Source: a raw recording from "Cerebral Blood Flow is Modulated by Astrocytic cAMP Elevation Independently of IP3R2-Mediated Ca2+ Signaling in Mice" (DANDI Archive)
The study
The authors ask whether a rise in cAMP in astrocytes, which wrap brain blood vessels, changes vessel diameter, and whether this needs calcium release through IP3R2. In the test mice, cortical astrocytes express bPAC, an enzyme that makes cAMP under blue light. Control mice, IP3R2 knockouts, startle and whisker stimulation serve as comparisons.

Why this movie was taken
It is one of many recordings, from the control group for the bPAC mice: an awake male C57BL/6j, about 10 weeks old, given blue light from 14.2 to 15.2 s. Somatosensory cortex is seen from above by one-photon macroscope. A red astrocytic calcium indicator brightens as calcium rises; vessels are dark and single cells are not resolved. Left: fluorescence, fixed contrast. Right: smoothed brightness change from the first 14 s (mid-grey none, white brighter, black dimmer; -20% to +20%). The even flash during the pulse is light leaking into the camera. The clip is an excerpt, 0 to 89.4 s, 150 frames 0.6 s apart, each averaging three raw frames. Scale not recorded. Motion and bleaching are uncorrected; blood volume, movement and bleaching also alter brightness.

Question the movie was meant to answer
In a control mouse, does astrocyte calcium signal or vessel appearance change around a blue-light pulse, and if so when and where?

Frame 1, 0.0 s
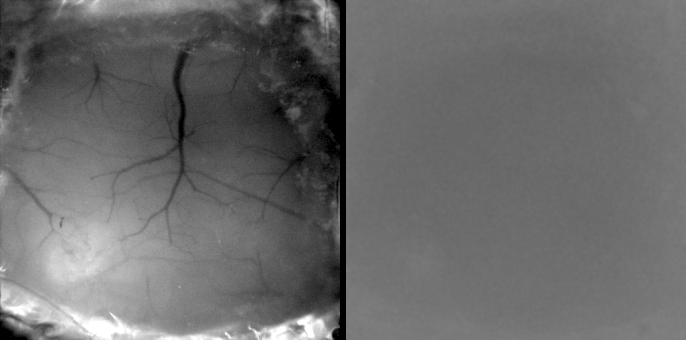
The astrocytes of this awake mouse's somatosensory cortex are near rest, with the indicator reporting their pooled calcium. The change map is almost uniform and slightly darker than mid-grey, so the tissue starts a few percent below its own 14 s average, with no local hot spot. That small offset could be slightly lower calcium, more blood absorbing the light, or drift.

Astrocytes tile the cortex and wrap its vessels with endfeet. In other work, noradrenaline released during arousal drives Gq signalling and IP3R2-dependent calcium release in them, often across wide areas at once. Vessel tone is set by the contractile mural cells of the wall, which respond to neurons, astrocytes and neuromodulators. Here the surface vessels stand out because haemoglobin absorbs light; the thick central trunk with converging branches is probably a vein. The brighter patch near one edge of the window may reflect denser indicator expression, not activity.

As a control, this mouse presumably lacks bPAC, so the blue pulse should not make cAMP in its astrocytes. It tests what light alone does: the animal may see it and become aroused, and in other work blue light itself has altered vessel tone. Spontaneous arousal can also raise calcium at any time.

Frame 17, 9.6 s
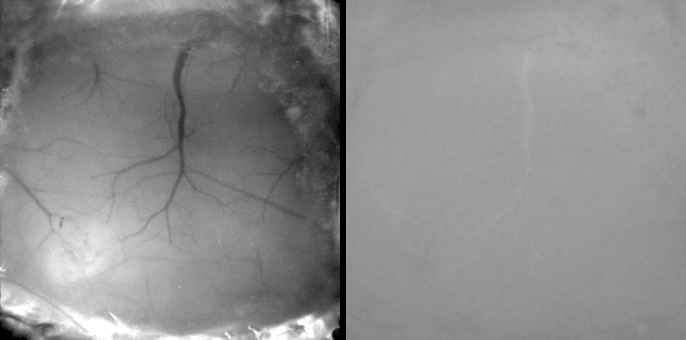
The cortex brightens almost everywhere at once, about 4.6 s before the blue pulse, so the light cannot be the cause. Until 7.8 s the change map only flickers below average; it crosses average by about 9.0 s and is some 4 to 5% above it by 9.6 s, with no spreading front. One possibility is spontaneous arousal: noradrenaline reaching wide areas could raise astrocyte calcium together. But most of the window margins rise nearly as much, so reduced blood absorption or diffuse light could contribute, and this one frame cannot separate them. Sideways movement is a poor explanation, because the brain shifts by only about 2% of the trunk's width.

The central trunk and some branches brighten slightly more than the tissue. Less blood in the light path or more oxygenated blood could do this; in other work, large cortical draining veins lose haemoglobin soon after a mouse starts to move, before the arteries fill [PMC11931294]. Extra light, which makes a larger percentage change in dark vessels, could add to it. No clear change in vessel width is visible, so this is not evidence of constriction.

The initial dark offset now looks largely explained by this later rise lifting the 14 s average.

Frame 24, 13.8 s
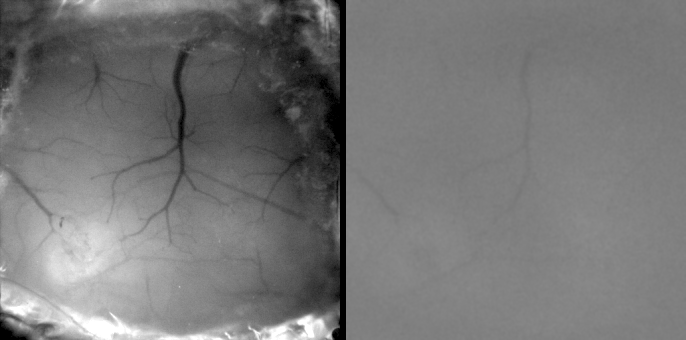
The cortex holds its brightening for about 3 s, then loses nearly all of it between 12.6 and 13.8 s, still before the blue pulse. From 10.8 to 12.6 s the rise is clearly stronger in the tissue, about 7% on one side of the central trunk against roughly 2 to 4% at the window margins. That allows a real astrocyte calcium component, though blood changes or a different background could give the same pattern. The collapse follows the same map: the side that led loses about 7% in 1.2 s, the rest of the tissue about 5%, and the margins only 3 to 4%. In other work, astrocyte calcium usually decays over several seconds, so returning blood absorption or fading diffuse light probably drives part of it.

The trunk and several branches go from near the tissue level to darker by 13.8 s. More blood or less oxygenated blood in them would fit, and the brain has not measurably moved. Slight dilation is possible, but no width change is clear. The pulse will therefore arrive on an unsettled baseline.

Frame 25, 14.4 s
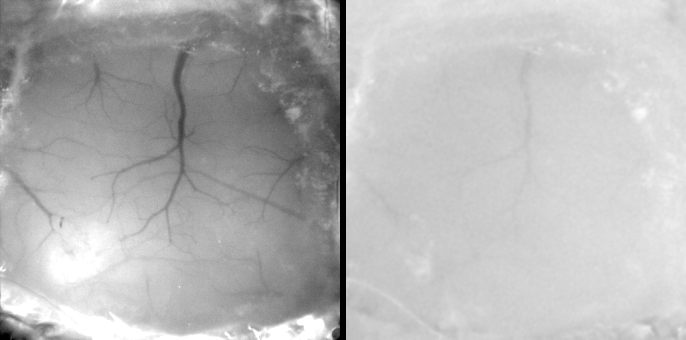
The blue pulse has reached the cortex, but the astrocytes' response, if any, cannot be read yet. The whole window jumps from near baseline to well above it within one 0.6 s step, as expected from light leaking into the camera. The non-neural margins brighten even more than the cortex, with the strongest patches in the pale material at the window edge. This pattern fits scattered light, not indicator in astrocytes.

The central trunk and its branches gain less than the surrounding tissue, probably because haemoglobin absorbs blue light strongly, and they were already slightly dark at 13.8 s. Their width does not clearly change, so this is not evidence of dilation. It also weakens my 9.6 s suggestion that extra light would raise the vessels proportionally more, at least for this blue leak.

Without bPAC, no cAMP rise is expected in these astrocytes. Any arousal caused by seeing the light must be judged after 15.2 s.

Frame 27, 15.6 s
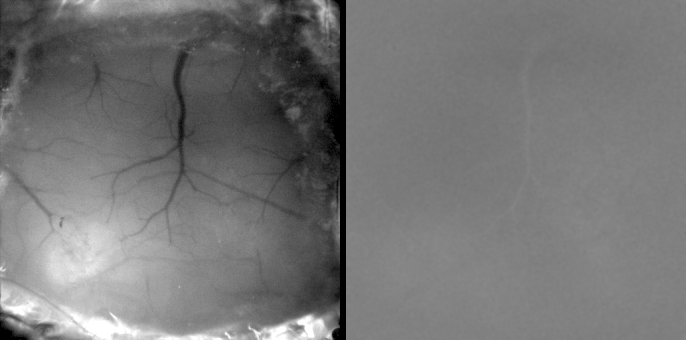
The astrocytes show no calcium rise outlasting the pulse: once the blue light ends at 15.2 s, the cortex falls back to about baseline by 15.6 s. The bright patches in the pale margin material vanish too, confirming that the flash was scattered light. The intermediate level at 15.0 s is probably a frame only partly lit, not decaying calcium. This excludes only a large, immediate response, since arousal-driven astrocyte calcium in other work often takes a second or more to build.

The central trunk and its lower continuation are now faintly brighter than the tissue, reversing their relative darkness at 13.8 s. Less blood or more oxygenated blood in this probable vein could cause that; the brain has not measurably moved. The trunk's width does not clearly change, so constriction is not shown. The vein's brightness was already swinging before the pulse, so this reversal cannot yet be credited to the light. The same vein did not brighten after a 3 s pulse under anaesthesia, but it did so faintly at this moment in another awake recording of this mouse, so brief arousal caused by the light is not excluded.

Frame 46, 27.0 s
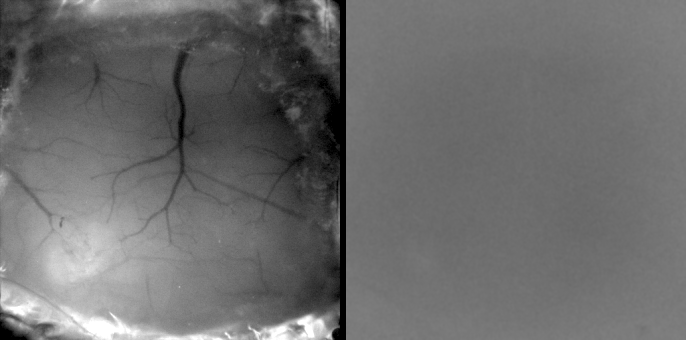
The astrocytes show no delayed calcium rise in the 12 s after the blue pulse, long enough for a strong arousal response of the kind described in other work to build. The cortex instead dims slightly, to a few percent below its pre-pulse average by about 19 s, and stays near there to 27.0 s with only small fluctuations and no local hot spot.

Part of this deficit is probably the return to the quiet state seen at the start, because the brightening at 9.6 to 12.6 s inflated the average. The cortex lies a little lower than the window margins, however, so something in the tissue may contribute: more blood absorbing light, slightly lower calcium, or bleaching of the indicator.

The central trunk loses its relative brightness by 17.4 s, regains a trace around 21.6 to 23.4 s, then blends into the tissue again. Such weak swings, with no visible change in width, fit ordinary blood fluctuation or slight movement better than a sustained vessel response to light.

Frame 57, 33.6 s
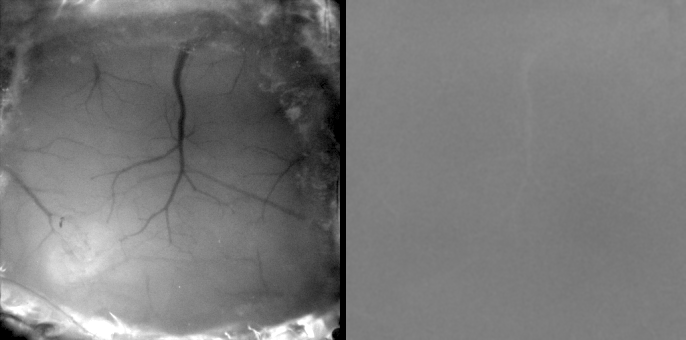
The cortex begins a second broad brightening, about 17 to 18 s after the blue light ended. It stays a few percent below its pre-pulse average through 31.2 s, starts to recover at about 31.8 s, and is near that average by 33.6 s. That delay makes a direct light response unlikely; the similar unprompted rise at 9.6 s makes spontaneous arousal or movement a better guess. Astrocyte calcium may contribute, but the rise is strongest toward the window edge where the trunk exits and includes the margins, while tissue on one side of the lower trunk lags, so it is not specific to astrocytes.

The central trunk is faintly brighter than the tissue from about 29.4 s and clearest at 33.6 s, along with its lower continuation. Much of that trace is no stronger than the one seen around 24 s without any event, so only the last step is likely to belong to this rise. Less blood or more oxygenated blood in this probable vein would fit. No width change is clear, so constriction is not shown.

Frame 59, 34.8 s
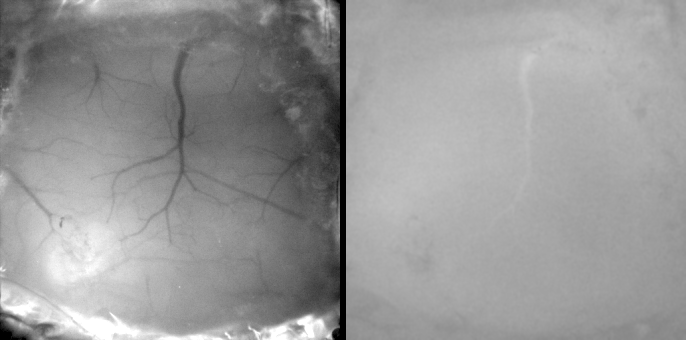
The cortex's second brightening accelerates, and a real astrocyte calcium rise becomes more plausible. Most of the tissue climbs from near its pre-pulse average to about 7% above it in 1.2 s. The gain is greatest, near 9%, on one side of the central trunk and smaller at the window margins, approaching the tissue-weighted pattern of 10.8 to 12.6 s. Noradrenaline released during spontaneous arousal would fit. The margins still rise by 3 to 7%, so less blood absorption or diffuse light is probably mixed in; sideways movement of the brain is too small to matter.

The vessels lead slightly: at 34.2 s the trunk and several branches brighten more than the tissue, and by 34.8 s most branches blend in while the trunk and its lower continuation stand out even more. Veins emptying as the animal becomes active, as reported with locomotion in other work [PMC11931294], would fit, but behaviour was not seen here and width does not clearly change.

The bright patch I linked to dense indicator contains mottled spots that gain less, so some of its light may be calcium-insensitive fluorescence.

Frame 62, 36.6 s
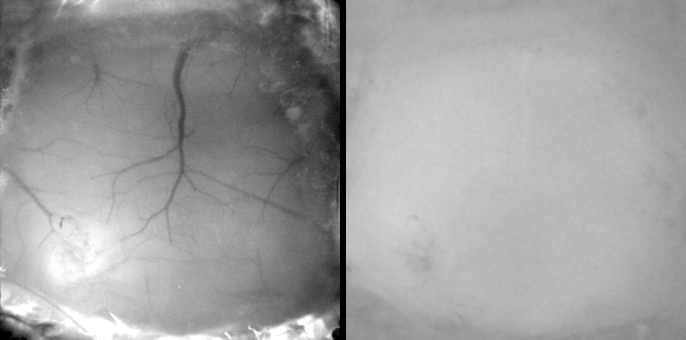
The astrocytes are now the most likely source of the growing signal, because the rise has taken the shape of the exposed cortex. After no net gain at 35.4 s, the tissue climbs to about 9% above its pre-pulse average by 36.6 s, and to about 11% on the side of the central trunk that led, while much of the window margin stays at 4 to 7%, so the cortical border stands out. Tissue across the trunk and below it partly catches up, with no sharp front. A build-up over 2 to 3 s fits widespread noradrenaline-driven calcium release, as described in other work during arousal [PMC10089924]. Arousal is still a guess. Fine detail in the margins does not brighten with them as it did under the blue flash, so their rise looks more like diffuse light, perhaps scattered from the cortex, than extra illumination.

The trunk loses its relative brightness within 0.6 s, by 35.4 s, and regains only a faint trace. The brain barely moves and the trunk does not blur, so a quick change in the vein's blood content or oxygenation remains possible, with tissue calcium catching up beside it. Its width does not visibly change.

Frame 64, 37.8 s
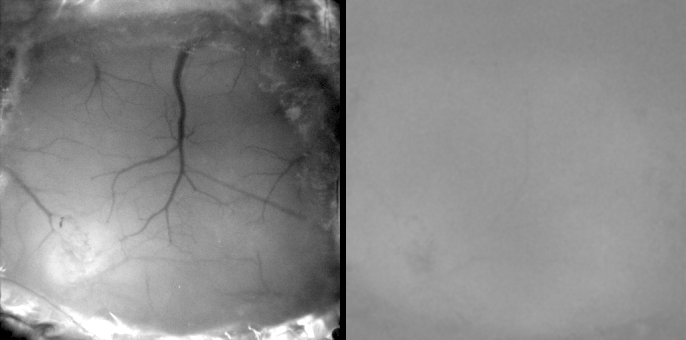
The cortex loses more than half of its brightening in 1.2 s, from about 9% above its pre-pulse average to roughly 4%. The side of the central trunk that led the rise loses most, about 7%, against 4 to 5% across the trunk and 2 to 4% at the margins. The fall therefore keeps the shape of the exposed cortex. Astrocytes clearing calcium could drive part of it, but in other work this usually takes several seconds, so blood returning to the tissue and absorbing light probably adds to it. The tissue still sits a little above much of the margin, and this remainder is the better candidate for astrocyte calcium.

The trunk and its lower continuation turn from faintly brighter to faintly darker than the tissue, as at 13.8 s when the first brightening collapsed. That repeat suggests one recurring process, perhaps a bout of movement or arousal with blood returning afterwards. The brain has not measurably shifted. The dark trace is thin, so slight dilation is possible; no width change is clear.

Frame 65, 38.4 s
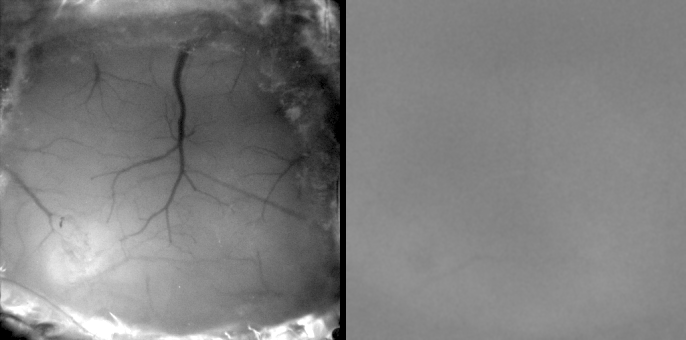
The cortex loses nearly all of its remaining brightening in one 0.6 s step, from about 4% to roughly 1% above its pre-pulse average. The tissue falls more than the margins, so the cortical border almost disappears, and the side of the central trunk that led the rise is now among the dimmest areas. I called that tissue-weighted remainder the better candidate for astrocyte calcium at 37.8 s, but losing most of it this fast weakens that reading. Blood returning to the tissue could absorb light and hide calcium that is still raised; in other work, arousal is often followed by such a blood-volume increase. Movement ending would also fit.

The trunk's dark trace fades to a hint, while a branch beside the bright patch is faintly darker than its surroundings. Neither vessel visibly changes width, so dilation is not shown. The mottled spots fade too, as expected if they simply gained less than the tissue around them, though a shift reversing could also explain it.

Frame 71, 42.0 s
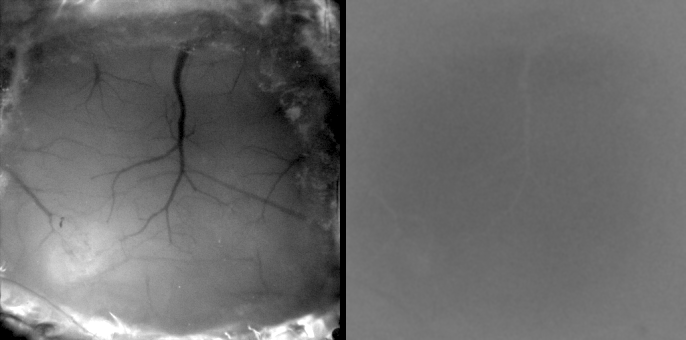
The cortex finishes its recovery and settles back into the dim state seen before the second brightening, falling from about 1% above its pre-pulse average to roughly 4% below it. The drop slows along the way and nearly levels off by 41.4 to 42.0 s. This slower tail could include astrocytes clearing calcium, with blood settling as well. The tissue ends darker than the margins, but by the same amount as at about 20 s and close to the start of the recording, so this is the resting state measured against a raised average, and no lasting loss of calcium or gain of blood needs to be invoked.

The central trunk becomes brighter than the tissue from 40.2 s, followed by its lower continuation and faintly a branch near the bright patch. This is mainly the tissue dimming more than the vessel; more oxygenated blood draining into a vein would fit. No width change is clear. The trunk went from dark to bright in the same order after the first collapse, so its reversal at 15.6 s may have belonged to that episode. That reversal was quicker, however, and had faded by 17.4 s, whereas this one is still growing, so a part played by the blue pulse is not excluded.

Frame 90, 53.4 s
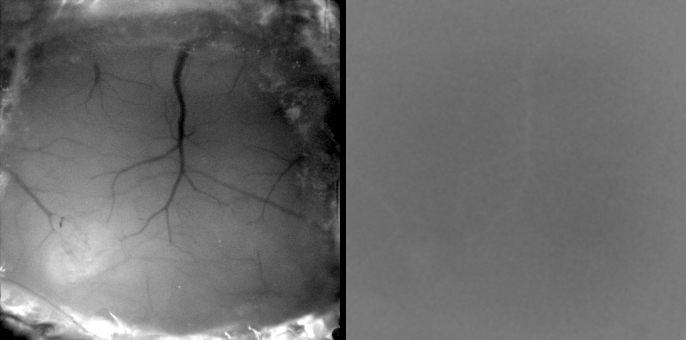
The astrocytes stay quiet for these 11 s: the cortex holds roughly 3 to 4% below its pre-pulse average, apart from a shallow recovery to about 2 to 3% below at 46 to 48 s, with no local hot spot or third broad brightening. The slower tail that might have been calcium clearance has therefore finished by about 42 s.

The tissue also remains a little dimmer than the margins. The cortex is most likely at its resting level, measured against an average inflated by the first brightening, with some indicator bleaching that affects the expressing tissue more than the margins. In this mouse's anaesthetised recording, where no brightenings occur, the tissue fades smoothly by nearly 2% over the same time and the margins by about half as much.

The central trunk stays faintly brighter than the tissue, joined by a side branch around 45.6 s, nearly blends in by about 49 to 50 s, and returns by 53.4 s. These swings occur without a major tissue event or visible width change, so ordinary fluctuations in blood oxygenation or volume are enough to explain them.

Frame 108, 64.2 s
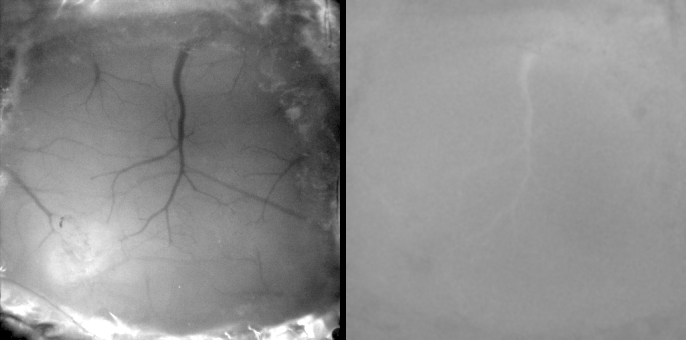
The cortex stays quiet through 62.4 s, drifting slowly upward over the last few seconds, then enters a third broad brightening, climbing from about 2% below its pre-pulse average to roughly 4 to 5% above it by 64.2 s. It comes some 48 to 49 s after the blue light ended and resembles the earlier episodes, one of which preceded the pulse. Spontaneous bouts of arousal or movement are therefore the better guess for all three.

Astrocyte calcium may contribute, but this early rise is not specific to it. The margins brighten too, and tissue beside the lower trunk lags, as at 33.6 s. Any brain shift is tiny, about 2% of the trunk's width, and cannot produce the tissue rise.

The trunk gains more than the tissue, most in its thick segment near the exit, and its continuation follows, as at the two earlier onsets. Its contrast in the fluorescence image weakens, yet its outline does not broaden as it would with defocus. Less absorbing blood in this probable vein, with some added diffuse light, fits better. The width changes too little to demonstrate constriction.

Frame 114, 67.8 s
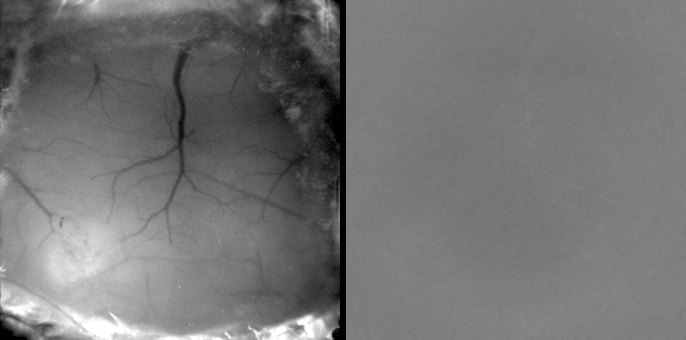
The cortex's third brightening peaks briefly and collapses. Tissue on one side of the central trunk climbs to about 7% above its pre-pulse average by 65.4 s, outgaining the margins, then falls 8 to 9% by 67.8 s, ending slightly below that average. Widespread astrocyte calcium could contribute to the tissue-weighted peak. Most of the loss takes under 2 s, and the leading side falls two to three times as far as most margins, so returning blood absorption, calcium clearance or both could drive it. The side that gained most is again among the dimmest areas, as at 38.4 s, which would fit blood refilling it.

The trunk loses its strong relative brightness by 64.8 s, as its fluorescence contrast recovers, without measurable brain displacement or blurring. A brief loss of absorbing blood from this probable vein, quickly restored, would fit. Only a faint bright trace remains, and no width change is clear. During the collapse the trunk dips to about half the faint brightness it had before the episode but does not turn dark, so the dark phase seen in the first two collapses returns only in weaker form.

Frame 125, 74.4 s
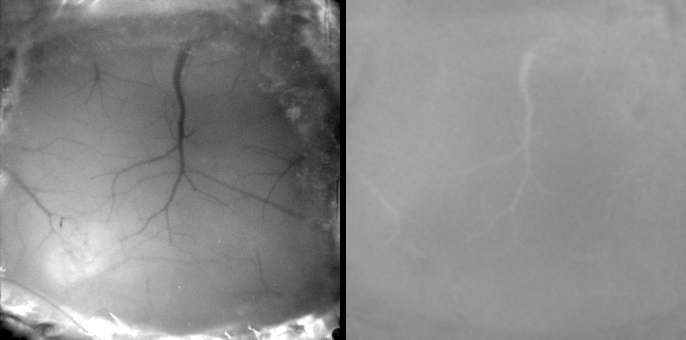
The cortex returns to its dim resting state and then starts a fourth broad brightening, only about 10 s after the third began. The tissue sinks to roughly 4% below its pre-pulse average by 72.0 s, a slow tail that astrocyte calcium clearance or blood refilling the tissue could produce. The tail pauses at about 69 to 70 s, when the trunk and branches turn distinctly paler than the tissue, the same rebound that followed the earlier collapses. The tissue then recovers to about 2% below average by 73.2 s and jumps to about 4% above it by 74.4 s. The irregular spacing of these episodes fits spontaneous arousal or movement, not a delayed light response.

The vessels lead again: the central trunk and several branches brighten at 73.2 s while the tissue is still dim, then gain most as the tissue jumps. As at 64.2 s, their fluorescence contrast weakens without broadening or a clear width change, so less absorbing blood, with some added diffuse light, is likelier than defocus or demonstrated constriction. The brain shifts slightly at 73.2 s, by less than 3% of the trunk's width, as it might when the animal stirs. Astrocyte calcium may be joining in, but the margins rise too, and tissue beside the lower trunk lags, so this onset does not isolate it.

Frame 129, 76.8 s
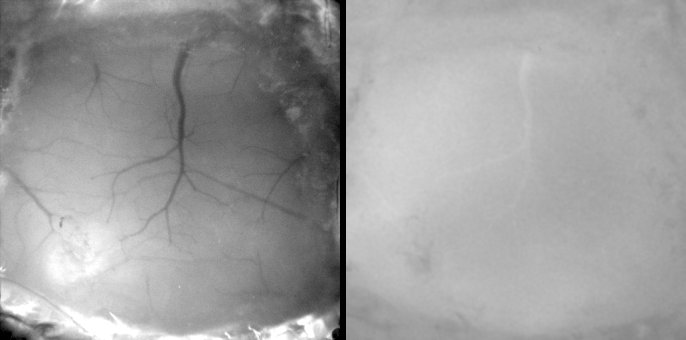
The cortex's fourth brightening becomes strongly regional: tissue on the side of the central trunk that led earlier episodes climbs from about 5% to roughly 11% above its pre-pulse average, matching its peak at 36.6 s, while tissue across the trunk reaches about 7%. The difference appears by 75.0 s and grows, with a soft boundary near the long side branch but no advancing front. Spontaneous noradrenaline release raising astrocyte calcium fits this 2 s build-up, and uneven indicator expression or regional blood changes could shape the boundary. The last step, however, adds about 3% in 0.6 s in the tissue and 2 to 3% in the margins, so a window-wide component such as diffuse light or reduced blood absorption is mixed in.

The trunk and branches lose most of their relative brightness by 75.6 s, regain part of it at 76.2 s, then begin to fade. The brain's position changes by no more than about 2% of the trunk's width through these reversals, so they may be real, quick changes in the blood absorbing light, but behaviour was not recorded here. No width change is clear. The mottled spots again gain less than their surroundings.

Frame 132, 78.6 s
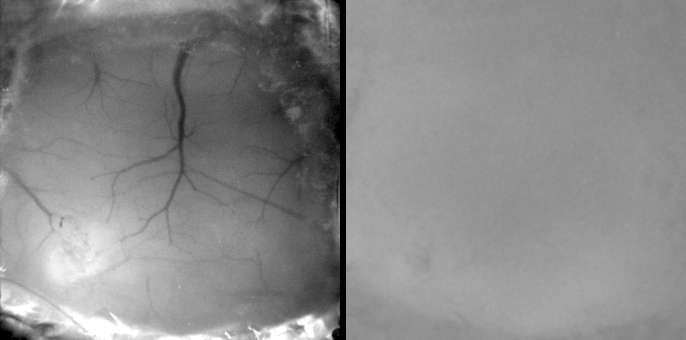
The cortex holds its fourth brightening near its peak for only about 0.6 s more, then loses most of it. The side of the central trunk that led stays near 11% above its pre-pulse average at 77.4 s, while tissue across the trunk gains slightly. By 78.6 s the leading side has fallen to roughly 4% and the tissue around the lower trunk to about 3%, so the regional difference shrinks. The margins fall too, but by less. Astrocytes in other work usually clear calcium over several seconds, so returning blood absorption probably drives part of this drop. The larger loss where the rise was greatest could also include some calcium decay.

The long side branch blends into the tissue by 77.4 s and the trunk by 78.0 s. The trunk does not go darker than its surroundings, but it loses the faint brightness it had at rest before this episode, so it absorbs relatively more light than it did then, a milder form of the dark phase at 13.8 and 37.8 s. A vessel near the bright patch becomes faintly darker than its surroundings, as at 38.4 s, which would fit refilling. No vessel visibly changes width, so dilation is not shown.

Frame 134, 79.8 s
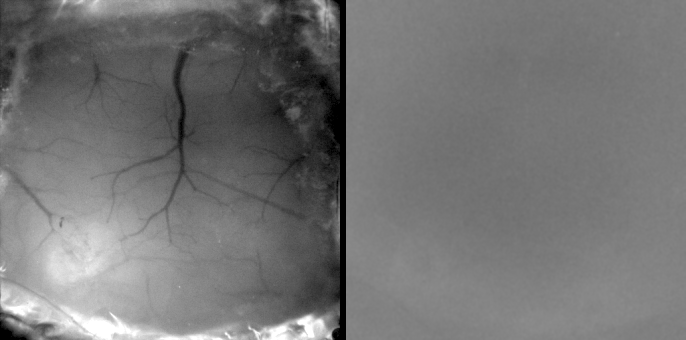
The cortex loses the rest of its fourth brightening, falling from roughly 4% above its pre-pulse average to about 1 to 2% below it in 1.2 s. The leading side of the central trunk has now dropped about 13% in 2.4 s and is again among the dimmest areas, along with tissue around the lower trunk, while the margins fall less and sit nearer the average. Astrocytes clearing calcium may contribute, but in other work this usually takes several seconds. Blood refilling the tissue and absorbing light, or a bout of movement ending, probably adds to the drop, as after the second and third episodes.

The trunk and branches stay close to the tissue level, with the trunk just starting to regain its resting faint brightness. Across the four collapses the vein dims relative to where it stood before each rise, most clearly in the first two, so a refilling vein is a consistent if small feature. The dark vessel trace near the bright patch fades by 79.8 s. No vessel visibly changes width.

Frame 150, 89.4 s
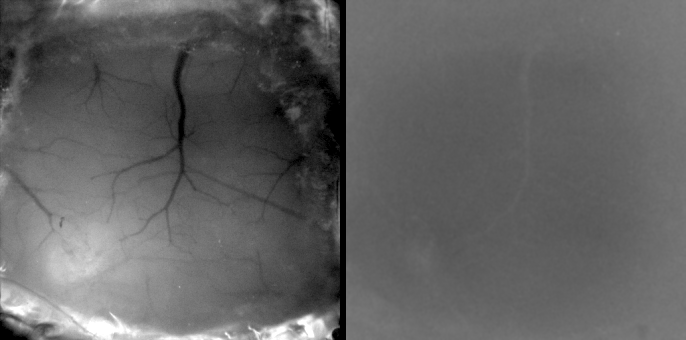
The cortex returns to its dim state and settles slightly below earlier quiet periods. Tissue first dips to about 2% below its pre-pulse average at 80.4 s, recovers to under 1% below at 81.6 to 82.2 s, then falls to roughly 5% below by 86.4 s and holds. Most of the fall comes between about 82 and 85 s, slow enough to include astrocytes clearing calcium. The margins dim less. Indicator bleaching probably explains much of the lower final level, since it lies only 1 to 2% below earlier rests and this mouse's anaesthetised recording fades by a similar amount; blood refilling the tissue may add to it. The mottled spots lose less than their surroundings, supporting calcium-insensitive fluorescence there.

The central trunk and several branches brighten relative to the tissue at 81.6 s, together with that small tissue recovery, and largely blend in by 82.8 s. This looks like the rebound that followed the earlier collapses, perhaps with a small further arousal, and no full episode follows. The fainter trace from 86.4 s follows the tissue dimming. No width change is clear.

Overall, this control mouse shows no obvious pulse-locked calcium response and no clear vessel response; its broad brightenings, one before the light, look spontaneous.

